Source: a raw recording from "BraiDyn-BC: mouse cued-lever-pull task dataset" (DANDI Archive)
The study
Water-restricted, head-fixed mice learned over 15 sessions to pull a lever with the right forelimb within 1 s of a tone and hold it for water. The collection was made to relate cortex-wide activity to movement and learning.

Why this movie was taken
One of many routine recordings, not chosen for its content; training day 11, awake female VGluT1-Cre::Ai162 mouse, 142 days old. GCaMP6s in excitatory neurons reports population calcium, not single cells, through intact skull. Left panel: blue-excited fluorescence. Right: blue minus violet dF/F against each pixel's 25th percentile in this clip, -7.8% (black) to +24.8% (white); blood-flow signals may remain on vessels. Olfactory bulbs top, visual cortex bottom, left hemisphere left. 199 frames, 0 to 59.4 s, about 0.3 s apart, each averaging 9 raw frames, so faster events are blurred. Authors corrected motion; no bleaching correction stated. Scale not recorded. Tones (0.2 s): 3.9 s (pull too short, no water) and 51.4 s (successful); water 51.6 s. Lever-pull bouts recur throughout, many outside tones, the longest 51.5-57.3 s. Lick contacts: 0.5, 4.0-8.9, 12.7-18.6, 22.9-33.9, 37.4-37.9, 42.2-48.4, 51.5-59.4 s.

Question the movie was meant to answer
Does activity across the dorsal cortex change around tones, pulls, licking and water, and if so where and when?

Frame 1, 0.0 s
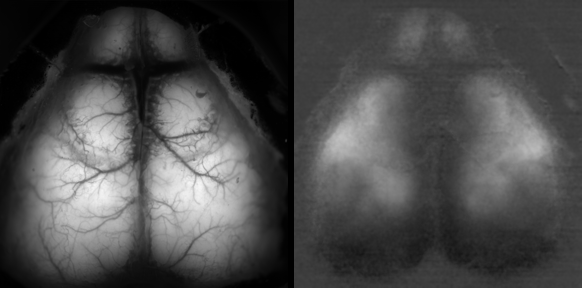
Excitatory neurons across both hemispheres of the dorsal cortex are being read out together, from frontal motor areas through somatosensory cortex to visual cortex, with the olfactory bulbs in front. When these cells fire, calcium enters and GCaMP6s brightens; the sensor decays over roughly a second, so each pixel reports a slow, pooled signal from many cell bodies and their processes. Pial vessels and the midline sinus absorb light and leave dark lines in the raw fluorescence. In this trained, thirsty mouse, a tone should engage auditory and motor circuits, a right-forelimb pull should recruit the opposite, left motor cortex, and licking should recruit orofacial areas on both sides. The recording tests how far those events can be separated.

The cortex is already active before the first tone. Signal is raised in a band from anterolateral frontal cortex to lateral somatosensory cortex, probably including mouth and face areas, and in a weaker patch nearer the midline, probably limb or trunk somatosensory cortex. The olfactory bulbs are mildly raised, while visual cortex sits below its own baseline. No pull or lick is registered yet. The near-symmetry fits orofacial movement or a shared behavioural state, but does not exclude a limb movement, because movement-related activity in mouse cortex is often widespread and bilateral [PMC8324299].

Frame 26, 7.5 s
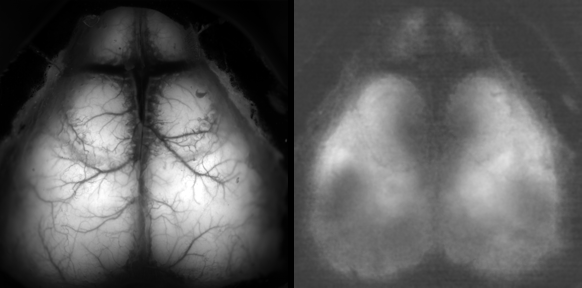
The cortex moves through brief, mostly bilateral surges that follow lever pulls more closely than the tone. After a lick and a pull near 0.5 s, excitatory neurons in anterolateral frontal cortex, probably tongue and jaw motor areas, surge on both sides by 1.2 s, with weaker recruitment of limb somatosensory cortex, then fall back by 2.4 s. A smaller surge peaks at 3.0 s with no pull or lick, so neither is required. Just before the tone, a patch in left somatosensory cortex, probably limb, is stronger than its right counterpart; this cannot be a tone response.

The tone, a short pull and the first licks arrive within 0.2 s, and by 4.2-4.5 s most areas have risen. That rise is gone by about 5.1 s, and most cortex is below baseline at 5.7 s with licking continuing. Another pull begins at 6.4 s: at 6.6 s medial frontal and lateral, probably whisker, cortex lead on both sides, and by 7.5 s lateral frontal, face and limb areas dominate, with visual cortex raised too. Since licking spans all these states, lick contact alone does not set cortical activity; movement or arousal around each pull is a better guess.

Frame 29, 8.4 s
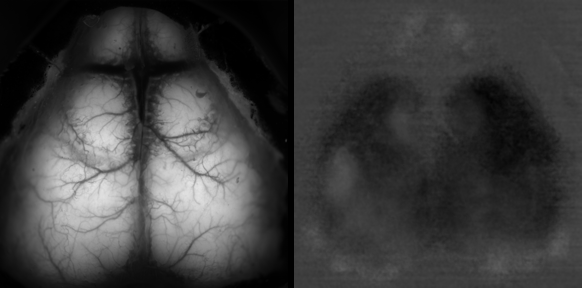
The cortex-wide surge collapses within about a second of a pull bout ending at 7.2 s, and excitatory populations fall from strongly raised to below baseline while licking is still being registered. The drop is not uniform. By 7.8 s limb somatosensory cortex is already fading while anterolateral frontal and face-related cortex hold on and posterior visual cortex, more on the right, briefly brightens. By 8.1 s most areas are near baseline, and by 8.4 s frontal and somatosensory cortex are suppressed, most deeply on the right. A patch in left lateral somatosensory cortex, probably face or whisker area, stays slightly raised, and the olfactory bulbs fade late.

Firing probably drops together across regions as movement-related drive or arousal ends. The fall is faster than GCaMP6s usually decays, however, so incompletely corrected blood-flow signal probably deepens the trough. Below baseline means less active than in quieter moments of this clip, not silent. The left patch may reflect right-sided sensory input, but that is a guess.

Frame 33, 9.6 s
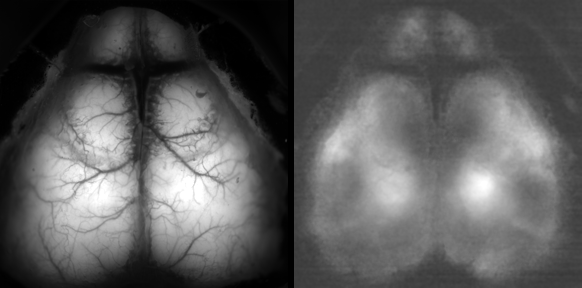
Excitatory activity rebounds from the trough around another short pull (8.6-8.9 s), first to slightly above baseline across the cortex and then as a focused surge. By 9.0 s a spot in right medial somatosensory cortex, probably hindlimb or trunk, leads. It peaks around 9.3 s while its left counterpart is still modest, and the left catches up partly by 9.6 s as anterolateral frontal and adjoining face-related cortex strengthen on both sides. Medial frontal cortex and a lateral somatosensory area, probably whisker, respond early but stay weak, so selected circuits are recruited on top of the general recovery. The olfactory bulbs rise last.

The build-up continues after the last registered lick at 8.9 s, so tongue contact is not needed to sustain it. Because the lever is pulled with the right forelimb, a lead on the same, right side argues against contralateral forelimb drive alone; sensory feedback from a left-sided postural or hindlimb movement during the pull is a reasonable guess, with callosal input or bilateral movement recruiting the other side. The midline vessels that stand out at 8.7 s probably carry residual blood-flow signal, unlike these diffuse cortical patches.

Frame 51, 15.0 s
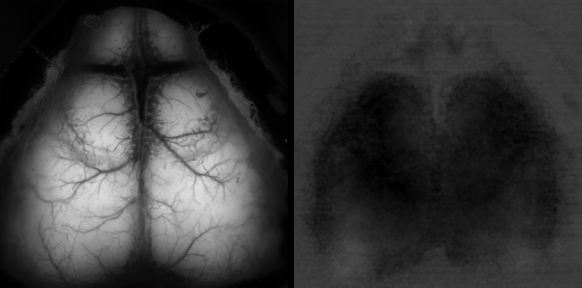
The cortex shifts from somatosensory and frontal activity to visual activity, then passes through two broad troughs. By 10.5 s the right-led medial somatosensory response has become nearly symmetric, and anterolateral frontal and face-related cortex are strong on both sides. By 11.4 s both fade as posterior visual cortex peaks bilaterally, about 20-25% above baseline. No tone or lick falls in this stretch; a brief pull is registered at 10.4 s, but the visual timing fits an internal change in arousal or visual input as well as it fits that movement.

Most areas are at or slightly below baseline at 12.3 s, though visual cortex stays mildly raised. A longer pull bout (12.6-13.7 s) begins with licking, and by 13.2 s activity is raised across the cortex, again including visual cortex. It weakens by 14.1 s, after the lever is released, and gives way to a deeper trough by 15.0 s with licking continuing and little body movement on the load sensor. Licking therefore accompanies opposite states again, whereas the raised state coincides with the pull.

The midline sinus and its tributaries stand out at 13.2 s, as at 8.7 s, in both cases just after a pull begins, so a vascular change probably shapes part of the broad rise.

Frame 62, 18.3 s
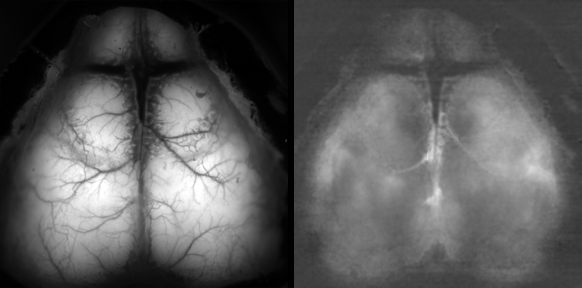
The cortex swings through two more troughs and rebounds during one unbroken bout of licking with no tone, and each rebound comes with a bout of lever pulling (15.7-16.3 and 17.8-19.3 s). Neither a cue nor lick contact alone can explain that; movement or arousal around the pull can. By 15.6 s visual cortex, stronger on the left, recovers first and medial frontal cortex returns to baseline, while lateral frontal and somatosensory areas stay suppressed. By 16.8 s the pattern has reversed: anterolateral frontal and face-related cortex are raised on both sides, and the lateral, probably whisker, area mainly on the right.

Most of this signal is gone by 17.1 s, with the olfactory bulbs outlasting it. At 17.7 s the deepest suppression lies in medial, probably limb and trunk, somatosensory cortex, while a right lateral patch is relatively spared. Activity is broadly raised again at 18.3 s, most in right lateral somatosensory cortex and less in medial frontal cortex.

The midline sinus and its tributaries brighten sharply at 16.2 and 18.3 s. The image barely shifts sideways then, so a blood-volume change at movement onset, or a small vertical brain movement, is the likelier source; the regional patches are safer evidence of neuronal activity.

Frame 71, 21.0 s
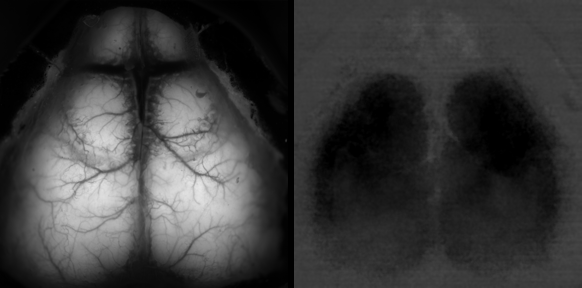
The cortex goes through another full surge and collapse, this time as both licking and a long pull bout (17.8-19.3 s) stop. By 18.6 s, around the last lick contact, excitatory neurons in left medial somatosensory cortex, probably hindlimb or trunk, are ahead of their right counterparts, the reverse of the lead at 9.0 s. A right-sided limb or postural movement during this pull is a reasonable guess.

By 19.2 s activity is nearly symmetric and strong through anterolateral frontal, face-related and limb somatosensory cortex, while medial frontal cortex and a lateral patch, probably whisker, are relatively spared. The sinus signal has faded by then, so blood flow in those vessels does not simply track the surge.

Medial areas fade first; lateral frontal and face-related cortex and the olfactory bulbs hold on through 20.1 s. By 21.0 s the cortex is far below baseline, deepest in frontal and anterior somatosensory areas and milder in visual cortex. The load sensor reads only about 0.2 of its session average over these two seconds, so the trough goes with stillness, although residual blood-volume signal may deepen it.

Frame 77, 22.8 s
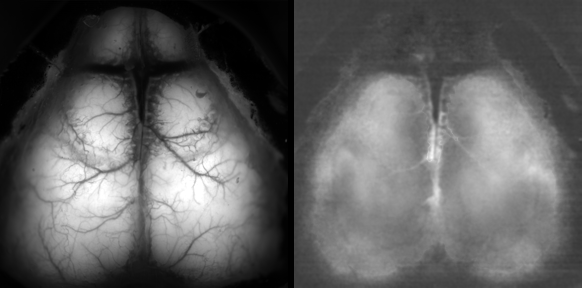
Frontal cortex leads a new cortex-wide surge that begins with a lever pull (22.3 s) and before the tongue is registered at the spout, so lick contact cannot have started it. Recovery from the trough is staggered: by 21.3 s medial and visual areas are back near baseline, while lateral somatosensory cortex, probably mouth and face, stays deeply suppressed on both sides. A second, shallower dip at 21.9-22.2 s spares medial frontal cortex and a left lateral patch, probably whisker, but includes limb somatosensory and visual cortex and the olfactory bulbs.

At 22.5 s frontal cortex rises abruptly on both sides, and by 22.8 s somatosensory and visual areas have joined, with a strip beside the midline weaker. Licking resumes only at 22.9 s. Movement or arousal accompanying the pull, with preparation of the tongue and jaw for licking, is a reasonable guess, and the load sensor also reports strong body movement from 22 s. The midline sinus and the skull margins brighten in the same step, so blood-volume change probably inflates the uniform part; the front-to-back order is safer evidence of firing.

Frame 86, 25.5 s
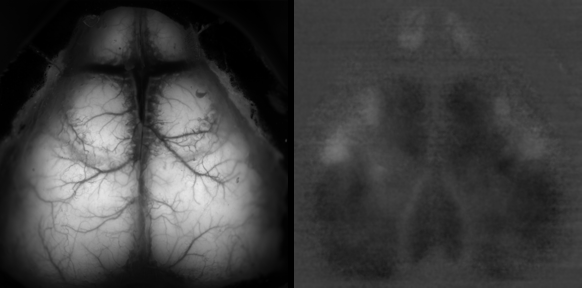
The cortex-wide surge resolves into selected, mostly bilateral circuits, then collapses after the pull ends (23.7 s) while licking continues. By 23.4 s excitatory neurons in medial somatosensory cortex, probably hindlimb or trunk, lead on the right, and a lateral patch, probably mouth or face, is strong on both sides. The olfactory bulbs are bright by 24.0 s, after the cortex, and the left medial area matches the right by 24.6 s. Then anterolateral frontal, face-related and medial somatosensory cortex stand out, while medial frontal cortex and a lateral patch, probably whisker, stay much weaker. The sinus loses its brightness by 23.4 s while these areas stay raised, which supports a neuronal contribution.

Most of the signal falls between 24.6 and 25.2 s. Anterolateral frontal and face-related cortex outlast medial somatosensory cortex, perhaps because licking still engages orofacial circuits. By 25.5 s medial frontal, whisker-related and posterior areas, including retrosplenial cortex, are below baseline. With no tone here, the end of pulling and of the movement or arousal around it is a better explanation than a task cue.

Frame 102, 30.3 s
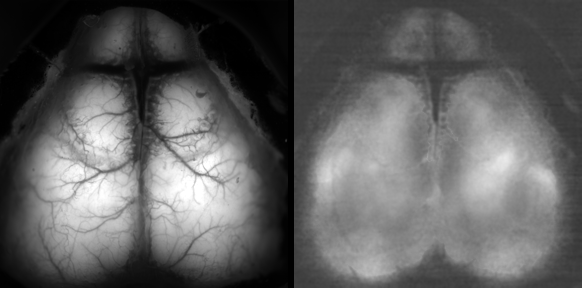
The cortex surges twice more during one unbroken licking bout with no tone, and both surges follow lever pulls (26.2-27.1 and 29.3-30.0 s), which points to recurring movement or arousal more than separate task responses. After a broad, weak rise at 26.4 s, excitatory neurons in medial somatosensory cortex, probably hindlimb or trunk, surge by 27.0 s, stronger on the right, with a lateral patch, probably mouth or face, on both sides. By 27.9 s activity has moved to anterolateral frontal and face-related cortex and the olfactory bulbs; by 28.8 s nearly all cortex is deeply suppressed. Medial frontal and retrosplenial areas recover first at 29.4 s, just as the second pull starts, and right-led limb somatosensory cortex is surging again by 30.3 s.

With the pull at 22.3 s, these bouts set a spacing of 3-4 s between surges, so the rhythm is probably that of the mouse's own untimed pulling rather than a fixed cortical cycle. The sinus and tributaries brighten at the start of each surge and fade within a second. Functional hyperaemia lagging each surge could deepen the troughs, so uniform swings remain suspect, while the regional order better supports firing.

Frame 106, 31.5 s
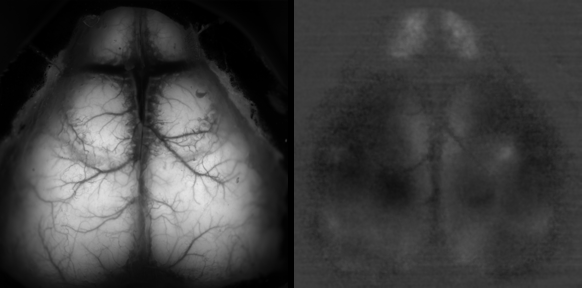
The surge that followed the 29.3-30.0 s pull narrows to one side and collapses within about a second, with licking still under way and no tone. By 30.6 s the broad rise has concentrated in right limb somatosensory cortex, most intensely at a spot that probably includes forelimb cortex, while its left counterpart responds less. By 30.9 s this focal spot and a left lateral patch, probably mouth or face, outlast the general decline. The lever is pulled with the right forelimb, so a right-sided focus fits feedback from the left forelimb or posture better than contralateral drive of the pull.

Most cortex is below baseline by 31.5 s, deepest in left medial somatosensory cortex; medial frontal cortex is relatively spared and the right spot lingers weakly. The olfactory bulbs stay raised. They also brightened and faded later than the cortex around 24 and 28 s, so a delayed response is the simplest reading, with sniffing or odour input as a possible driver.

Anterolateral frontal cortex stays modest throughout, unlike at 27.9 s, so the order of areas is not fixed from surge to surge. The sinus and tributaries darken from 30.6 s, consistent with rising blood volume deepening the trough, though the left-right difference needs more than a uniform vascular swing.

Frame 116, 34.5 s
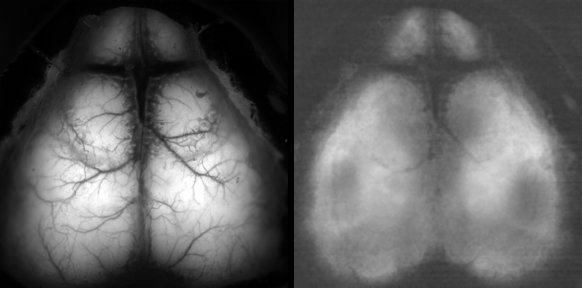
The cortex makes one weak, short-lived recovery around a brief pull at 31.9 s, then launches a strong bilateral surge around another at 33.6-33.8 s, as licking stops. By 32.1-32.4 s excitatory activity is modestly raised, most in right somatosensory cortex; by 33.0 s most areas are back near baseline and by 33.3 s frontal, face and limb areas are below it. Right posterior visual cortex is the exception: it is active almost alone, apart from fading bulb signal, which argues against a purely global swing. Left-sided visual input is a possible driver, but an internally generated response is equally open.

Medial frontal and retrosplenial cortex recover by 33.6 s, as the pull begins, and the surge spreads around the last lick at 33.9 s. By 34.5 s anterolateral frontal and limb/trunk somatosensory cortex are strong on both sides, while a lateral patch, probably whisker, is relatively spared. The surges near 9 and 19 s also came with pulls as licking ended, so movement around the pull is a simpler link than disengaging from the spout.

The sinus brightening vanishes within 0.3 s after 32.1 s, too fast for hyperaemia alone; a venous-pressure change or small brain movement with the pull probably contributes.

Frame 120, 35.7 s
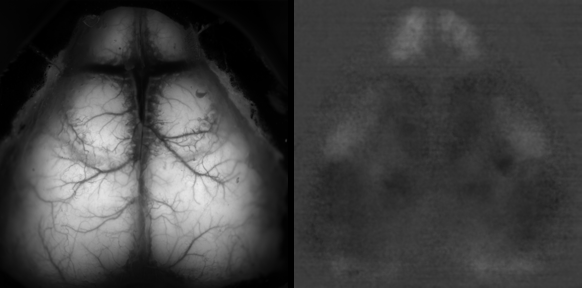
The surge collapses across most cortex in about a second, but the areas do not switch off together. Excitatory populations in medial frontal cortex weaken first, by 34.8 s, while anterolateral frontal and face-related cortex stay strong on both sides. Limb and trunk somatosensory cortex fades next and is near baseline by 35.4 s. By 35.7 s most areas are at or below baseline, leaving only weak face-related signal, a faint posterior visual patch on the right, and raised olfactory bulbs.

No licks or pulls are registered here, so the late face-related signal does not need ongoing tongue contact. Jaw or whisker movement, or simply slower decay from a higher peak, could explain it. The bulbs also peaked slightly after the cortex, so their persistence again looks like a delayed response, perhaps with separate drive from sniffing.

Small deeper troughs appear in left medial and right lateral somatosensory cortex, probably hindlimb/trunk and forelimb areas; the right one lies where the focal spot was active at 30.6 s. Local inhibition or lagging hyperaemia could produce them; this signal cannot separate the two.

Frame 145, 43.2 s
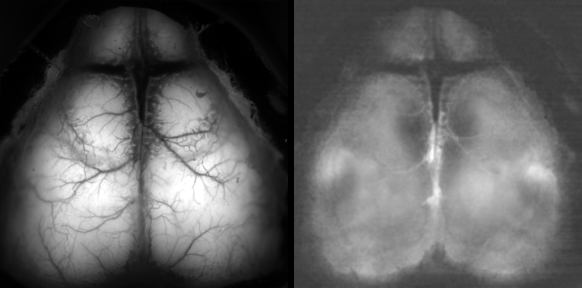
Face-related cortex swings from its deepest suppression to strong activity as pulling and licking start together, so this transition cannot be given to the mouth alone. A small broad rise at 36.3 s comes with neither, and by 36.9 s most cortex is in a trough, deep in face-related and left limb/trunk cortex, with the olfactory bulbs below baseline. Pulling and licking resume at 37.4 s. By 38.1 s frontal, face-related and right posterior visual cortex are raised while the bulbs are not; the bulbs rise only by 38.7-39.0 s, as the cortex fades. The sinus brightens briefly at 37.8 s and dims while the cortical rise continues.

After another trough at 39.6 s, an isolated pull at 40.1 s without licking is followed by a weak limb/trunk rise at 40.5 s. At 42.0 s lateral frontal and face-related areas are deeply suppressed on both sides while medial frontal cortex is at or just above baseline; the load sensor shows little movement, so stillness fits. Pulling and licking both begin at 42.2 s, and by 43.2 s lateral face patches and right limb/trunk cortex lead a broad surge in which medial frontal cortex is weak. Sinus brightening probably inflates the uniform part.

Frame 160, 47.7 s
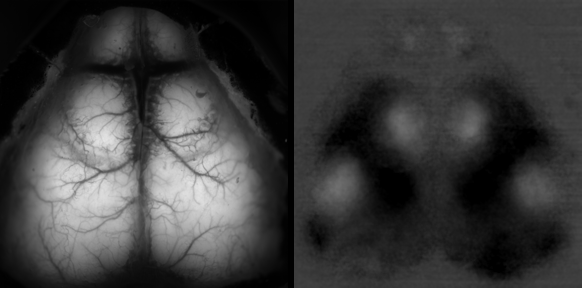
A paired frontal and lateral circuit switches on as the rest of the cortex falls silent relative to baseline, the clearest functional split so far. Two surges come first, both during licking and the second after a short pull (45.1-45.4 s). By 43.8 s limb/trunk and face-related cortex peak on both sides; by 44.7 s mainly anterolateral frontal and face areas, posterior visual cortex and the olfactory bulbs remain. The second surge, at 45.6-46.2 s, has little sinus brightening, so it is less suspect.

Both surges largely spare medial frontal cortex and the lateral patch, and at 46.8 s these are the most suppressed areas. Within 0.3 s they become the most active, about 10% above baseline in medial frontal cortex on both sides and in the left lateral patch, less in the right. By 47.7 s they are fading while anterolateral frontal, limb/trunk and right visual cortex are deeply suppressed. No tone or pull falls here. In other mice, whisker input excited barrel and whisker motor cortex and briefly suppressed tongue and jaw cortex [PMC8285666], so a whisking episode is a reasonable guess, and whisker fits the lateral patch better than auditory. Lagging hyperaemia could deepen the surrounding trough, but cannot easily lift these patches above baseline.

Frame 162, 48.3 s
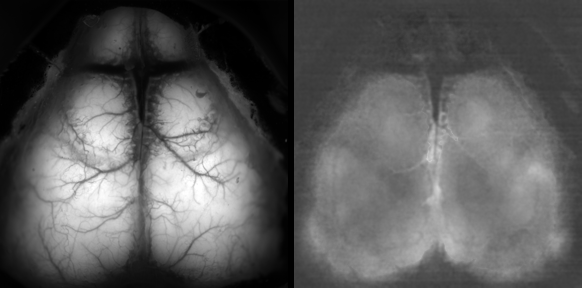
The paired frontal-lateral state ends because the surrounding cortex recovers around it, more than because its own neurons fall quiet. By 48.0 s medial frontal cortex is still raised on both sides and the left lateral, probably whisker, patch has weakened, while retrosplenial cortex rises along the midline. Limb/trunk cortex remains just below baseline, as does right visual cortex, and lateral frontal cortex is barely at it. By 48.3 s nearly the whole dorsal cortex is raised. The frontal patches barely stand out, the right lateral region is strongest among lateral areas, and medial limb/trunk cortex, among the most deeply suppressed before, lags. The olfactory bulbs have not joined.

This repeats the medial-first recovery seen at 29.4 and 33.6 s, and like those it falls at the start of a lever pull, here at 48.1 s, with no tone near. Movement or arousal around the pull is therefore a better guess than leaving the spout, though the last licks of the bout fall here too. The sinus, its tributaries and skull margins brighten in the same step, so blood-volume change probably inflates the uniform rise; the staggered regional order is better evidence of renewed firing.

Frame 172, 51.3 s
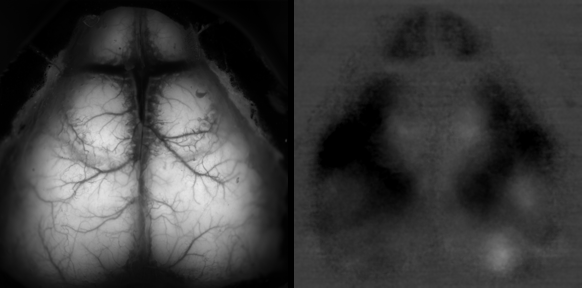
Visual cortex becomes the main active region once licking stops, and the motor and face-related areas then fall into deep suppression just before the tone. By 48.9-49.2 s excitatory neurons across the cortex have risen further, most strongly in visual cortex on both sides, with right forelimb somatosensory cortex close behind, and the olfactory bulbs have joined. The lateral, probably whisker, patches stay weaker. The sinus brightening is fading by then, so this larger rise is less suspect as a vascular effect.

Most of the surge outside visual cortex is lost by 49.8 s. At 50.4-50.7 s frontal and somatosensory areas are far below baseline, while visual cortex stays raised, about three times more on the right, where there is an intense focus. That focus recalls 33.0 s; left-field visual input or spontaneous local activity could drive it. By 51.3 s it has weakened, and medial frontal cortex and a right lateral patch are just above baseline, partly repeating the 47.7 s state. The mouse therefore meets the 51.4 s tone with orofacial and limb areas suppressed. The load sensor averages only 0.4 of its usual level from 50 to 52 s, which fits stillness.

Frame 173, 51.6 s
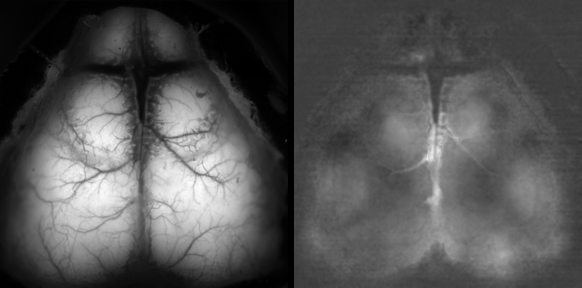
The cortex leaves its pre-tone trough as the tone, pull, first lick and water arrive within about 0.3 s, so this single step cannot assign the change to any one of them. Nearly all areas climb steeply together, but medial frontal cortex, retrosplenial cortex and the lateral, probably whisker, patches reach the highest levels because they start from near baseline on both sides. Limb/trunk and lateral frontal areas climb from deep suppression to only slightly above baseline, the right visual focus strengthens again, and the olfactory bulbs recover without a clear surge.

The near-symmetry gives no clear sign yet of left forelimb motor cortex driving the right-limb pull; GCaMP6s rises too slowly to exclude it. A pull about 0.1 s after tone onset is very fast, so movement may already have been under way. The same medial-first recovery came with untimed pulls at 29.3, 33.6 and 48.1 s, so it is not tone-specific and fits the start of pulling. The sinus and its tributaries brighten as they did at those pulls, so a vascular change or small brain movement probably inflates the uniform rise.

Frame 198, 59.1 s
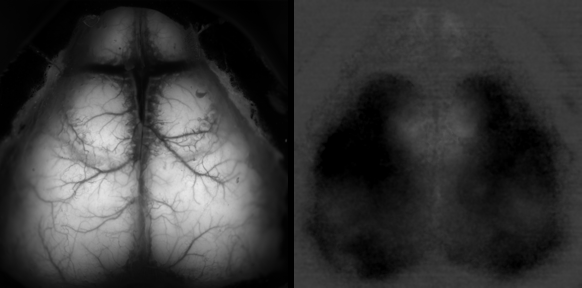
Reward collection and the long right-forelimb pull engage a sequence of mostly bilateral circuits, which ends in a deep trough after lever release while licking continues. Anterolateral frontal and face-related cortex peak at 52.2 s on both sides, when medial frontal cortex is also still raised. By 52.8 s the frontal signal has largely faded and limb/trunk cortex dominates, with lateral, probably mouth or face, foci. Limb/trunk and lateral foci persist at 54.0 s, after the sinus brightening has gone, supporting a neuronal contribution. At 55.2 s a frontal-to-face band and left visual cortex are raised while medial frontal cortex is suppressed.

Through most of the pull, left medial somatosensory cortex, probably hindlimb or trunk, exceeds its right counterpart, on average by about 3% of baseline, and at 56.7 s its focus far exceeds the right. Forelimb cortex shows no such bias, so right-sided postural feedback is a better guess than drive of the pulling limb. Both sides peak at 57.6 s, just after release.

By 59.1 s most cortex is far below baseline, with medial frontal cortex spared and the bulbs back near baseline. Untimed pulls gave similar surges, so none of this is clearly reward-specific; lagging hyperaemia may deepen the trough.

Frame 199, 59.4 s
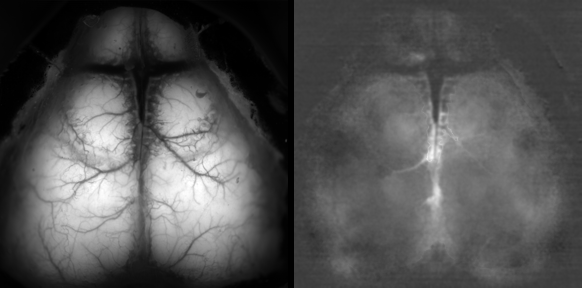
The cortex leaves its deep trough in a single 0.3 s step as a new bout of lever pulling starts at 59.2 s, with licking continuing and no tone. Frontal, somatosensory and visual areas mostly climb from below baseline to modestly above it. The medial frontal patches, spared in the trough, stay ahead on both sides, and retrosplenial cortex rises with them. Left face-related cortex, among the most suppressed areas, only reaches about baseline, and the olfactory bulbs do not surge.

This repeats the medial-first recoveries at 48.3 and 51.6 s, each at a pull onset, so movement or arousal around the pull is a better guess than delayed reward. The mid and posterior sinus and its tributaries brighten sharply while the front of the sinus stays dark; blood-volume change or a small brain movement at pull onset therefore probably inflates the uniform rise.

Across the clip, cortical activity changes reliably around lever pulls, with or without a tone or water: in 17 of 18 assessable bouts it rose within about a second of pull onset. Tone, water and licking add no separable response here, and with only two tones none can be isolated.

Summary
Excitatory neurons across the dorsal cortex moved through repeated, mostly bilateral surges and troughs, reported as pooled calcium by GCaMP6s. Surges followed the mouse's lever pulls: in 17 of 18 assessable bouts activity rose within about a second of pull onset, usually from a dip just before it, and 19 of 21 surges came with a pull. Surges at 3.0 and 36.3 s had none. Medial frontal, retrosplenial and lateral, probably whisker, cortex rose first, limb, anterolateral frontal and face-related cortex peaked about 0.9 s after onset, and the olfactory bulbs later still. Two-second activity also tracked body movement on the load sensor (r about 0.7), with deep troughs near 15, 21, 41 and 51 s when the mouse was nearly still.

Areas could also separate. Visual cortex dominated near 11.4 and 50.4 s, and at 47.1-47.7 s medial frontal and lateral, probably whisker, cortex were active while their surroundings were suppressed. Movement and arousal are plausible drivers, but arousal was not measured. The midline sinus brightened at most pull onsets with almost no sideways image shift, so blood-volume change or vertical brain movement probably inflates uniform rises, as at 18.3 and 59.4 s.

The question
Yes for pulls; not separably for tones, licking or water. Activity rose at 4.2-4.5 s around the first tone and at 51.6 s around the second, but each tone nearly coincided with a pull, and untimed pulls gave similar surges (22.5, 26.4, 48.3 s). Longer lick bouts began with a pull, as at 42.2 s, and continuing licking accompanied opposite states (13.2 and 15.0 s). Widespread bilateral movement-related activity is known in other mouse tasks [PMC8324299]. No consistent left forelimb response emerged: after most pulls right limb somatosensory cortex was slightly stronger. A left hindlimb or trunk bias during the long rewarded pull is suggestive, but a long pull by this mouse on day 6 showed the opposite. These are correlations; posture, arousal and licking change with pulling.

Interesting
1. Medial frontal and lateral cortex form a paired bilateral state (6.6, 47.1-47.7, partly 51.3 s), sometimes opposed to anterolateral frontal and limb areas. It could be a whisker circuit: whisker input in other mice excites such areas and briefly suppresses tongue and jaw cortex [PMC8285666]. The pairing is clear and recurs in this mouse on days 6 and 15; its identity is a guess. The link may not be direct, since blocking whisker motor input did not alter whisking activity in barrel cortex [PMC10860602]. Whisker video and silencing of one node would test it.

2. The olfactory bulbs lag the cortex by about 0.3-0.6 s, so they stay raised in the troughs at 31.5 and 35.7 s and rise only by 39.0 s after the 37.4 s pull. Sniffing or slow bulb haemodynamics could cause the lag. The lag is clear and recurs on days 6 and 15, its cause is not. Recording respiration and using a calcium-insensitive fluorophore would help.

3. Right visual cortex is active almost alone at 33.0-33.3 s and as a strong focus at 50.4-50.7 s, neither at a pull onset. This could be left-field visual input or spontaneous local activity. Two occurrences make it tentative. Repeating in darkness, tracking the eyes and mapping retinotopy would separate these.

